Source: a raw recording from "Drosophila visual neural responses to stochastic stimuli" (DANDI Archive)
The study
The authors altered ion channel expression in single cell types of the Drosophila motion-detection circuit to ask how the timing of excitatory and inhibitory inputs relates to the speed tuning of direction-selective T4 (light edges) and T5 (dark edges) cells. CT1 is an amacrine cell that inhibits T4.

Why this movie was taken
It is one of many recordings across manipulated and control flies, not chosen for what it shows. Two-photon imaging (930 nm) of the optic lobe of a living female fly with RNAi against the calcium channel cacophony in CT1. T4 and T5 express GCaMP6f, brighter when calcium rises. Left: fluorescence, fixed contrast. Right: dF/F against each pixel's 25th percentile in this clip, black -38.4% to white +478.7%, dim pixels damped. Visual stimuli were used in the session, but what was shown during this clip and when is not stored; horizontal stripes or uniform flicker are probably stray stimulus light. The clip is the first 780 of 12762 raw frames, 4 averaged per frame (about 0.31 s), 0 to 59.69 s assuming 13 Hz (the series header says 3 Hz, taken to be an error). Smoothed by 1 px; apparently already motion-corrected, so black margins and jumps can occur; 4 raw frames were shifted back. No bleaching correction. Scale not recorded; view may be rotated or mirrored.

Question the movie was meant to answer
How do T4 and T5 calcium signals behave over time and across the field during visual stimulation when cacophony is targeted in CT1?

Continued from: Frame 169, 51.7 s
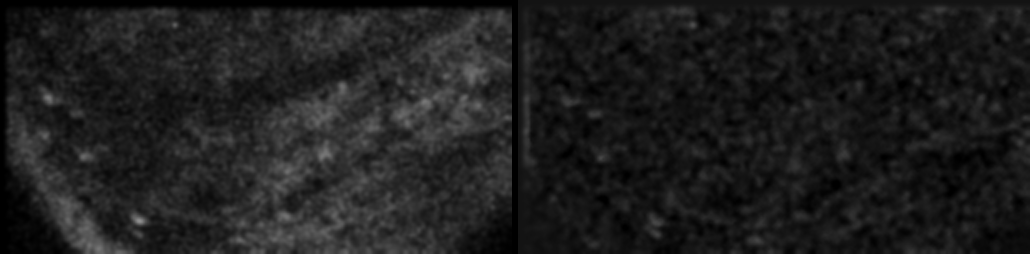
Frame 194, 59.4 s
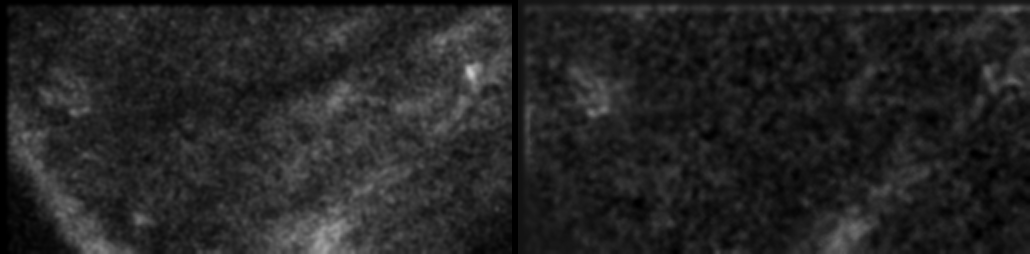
T4/T5 neurites stay near resting calcium for several seconds, then begin a fifth bout as the clip nears its end. From 51.7 to 56.6 s only persistent compact spots flicker with focus. At 56.9 s the lower stretch of the outer band starts to rise, and it stays raised in every frame to 58.5 s, sharp or blurred, so this is probably calcium and not focus. A few oblique strands near the lower end of the central band rise weakly at 56.9 s, and the fibres there become clearly active from 58.5 s. By 59.4 s three separated sites are up: the lower central fibres, a patch just inside the outer band, and a bright spot with a curved process at the far end of the upper band.

Tissue between them stays dark, so this is not stray light. The order (outer band, lower central fibres, then the tissue inside the outer band) is that of the first bout's opening, about 48.5 s earlier, and onset about 12 s after the fourth bout fits a recurring stimulus. A stimulus whose full cycle has come round again would explain both. Compact spots near the patch give way to fine strands, so refocusing contributes to its appearance. CT1 knockdown's effect remains unresolved without stimulus timing.

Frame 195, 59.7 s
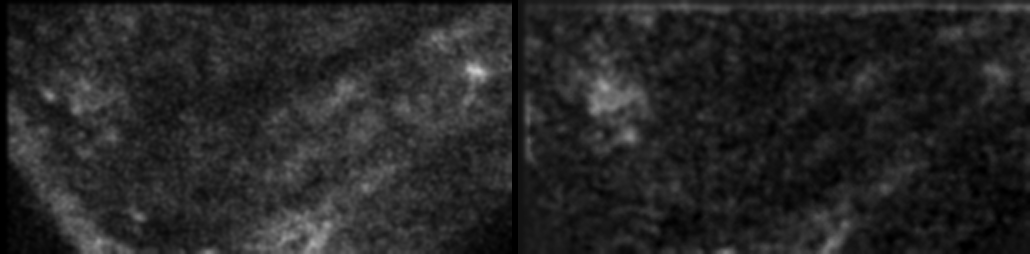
The fifth bout of T4/T5 activity strengthens at one site as the clip ends. Just inside the outer band, the two small spots and fine strands of 59.4 s give way to a broad, irregular patch with higher dF/F and a separate rounded spot beside it, probably several neighbouring terminals or arbors with rising calcium. The lower central-band fibres and the far end of the upper band weaken over the same step, so the rise is local and not stray light.

The plane shifts too: compact spots near the outer band sharpen, and the curved process at the upper band's far end disappears while the spot beside it stays bright in fluorescence. That site was therefore probably more focal than active at 59.4 s. Refocusing may also enlarge the patch, but its growth across a wide area favours real calcium.

The same tissue reached the same strength, about 180% dF/F, at 11.1 s, just before the first bout's peak. The clip therefore stops as the same cells replay the same sequence after about 48.6 s, four of the roughly 12 s intervals. A stimulus series repeating with that period is by far the likeliest cause, and a peak would be expected next. CT1 knockdown's effect cannot be judged from this without stimulus timing.

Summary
T4 and T5 compute local motion from light and dark edges, and their axons carry it to the lobula plate. CT1 is a GABAergic cell that contacts both T4 and T5 dendrites (PMC7069908), so cacophony knockdown should weaken or retime that inhibition. GCaMP6f reports the resulting T4/T5 calcium.

After a weak rise in the first seconds, calcium rose in local bouts starting at about 9, 21, 33, 45.5 and 57 s.
- First bout: It swept from the outer band toward the central band at 10.5–13 s, saturating dF/F, and one site stayed active to beyond 16.6 s before tapering.
- Second bout: It took the same path in the same order at 23.4–25 s and ended by about 28.5 s.
- Third bout: It swept the opposite way, from the bands to the outer band, at 33.2–36 s. Activity then returned in the central band at 36.6 s and moved to a row in the upper band that lasted until about 41.5 s.
- Fourth bout: It lit two sites at 46.5 s, peaked in the tissue between the bands at 47.1 s and was gone by 48.0 s.
- Fifth bout: It replayed the opening of the first, 48.6 s later, and was still rising at 59.7 s.

The focal plane swings between successive frames, so single steps are uncertain, but the sweeps survive averaging of neighbouring frames.

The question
Largely for behaviour over time and across the field; not for the knockdown. T4/T5 calcium is intermittent and patchy, and activity passes between neighbouring groups of neurites in a repeatable order. The best evidence is the sweep at 11.1–12.9 s, its repeat at 23.4–24.9 s, its reversal at 34.2–35.7 s, and the replay at 57–59.7 s (pattern correlation up to 0.85). These are very probably visual responses: four of five other flies, including two genetic controls, rise and fall at the same clip times (correlation of mean activity with this fly 0.71–0.84), while the fifth, with CT1 silenced by tetanus toxin, follows a different time course. Opposite sweeps fit opposite stimulus directions on the retinotopic map. Direction and speed tuning cannot be measured without stimulus records. Nor can an effect of CT1 knockdown be judged: single flies in different planes cannot be ranked, and local responses have similar typical widths, roughly 1.2 s, in knockdown and control flies.

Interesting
1. The bouts form a cycle. They begin about 12 s apart and the opening pattern returns after 48.6 s, so four stimuli may make one series. I am confident in the timing, which other flies share; the stimulus itself is inferred. Align the remaining frames to the stimulus records.

2. T4 and T5 may take turns. Fluorescence is raised by a similar amount in dim and bright tissue after the first and third bouts (clearest at 41–44 s) and sinks again during or after the second and fourth, here and in control flies. This looks like stray light from a brighter screen. If so, the first, third and fifth bouts are probably mainly T4 responses to light edges, and the second and fourth T5 responses to dark edges. Confidence is low to moderate. Separate T4 and T5 drivers and recorded screen luminance would test it.

3. Some responses outlast GCaMP6f decay. The first bout's last site holds for about three seconds before tapering, and the upper-band row takes about three to fade, whereas the fourth bout's cluster falls within one. A few control sites also stay active for three seconds or more, so long responses alone are not evidence of lost inhibition. Brief, identical edges in many knockdown and control flies, with volumetric imaging and a calcium-insensitive reference, would test this.

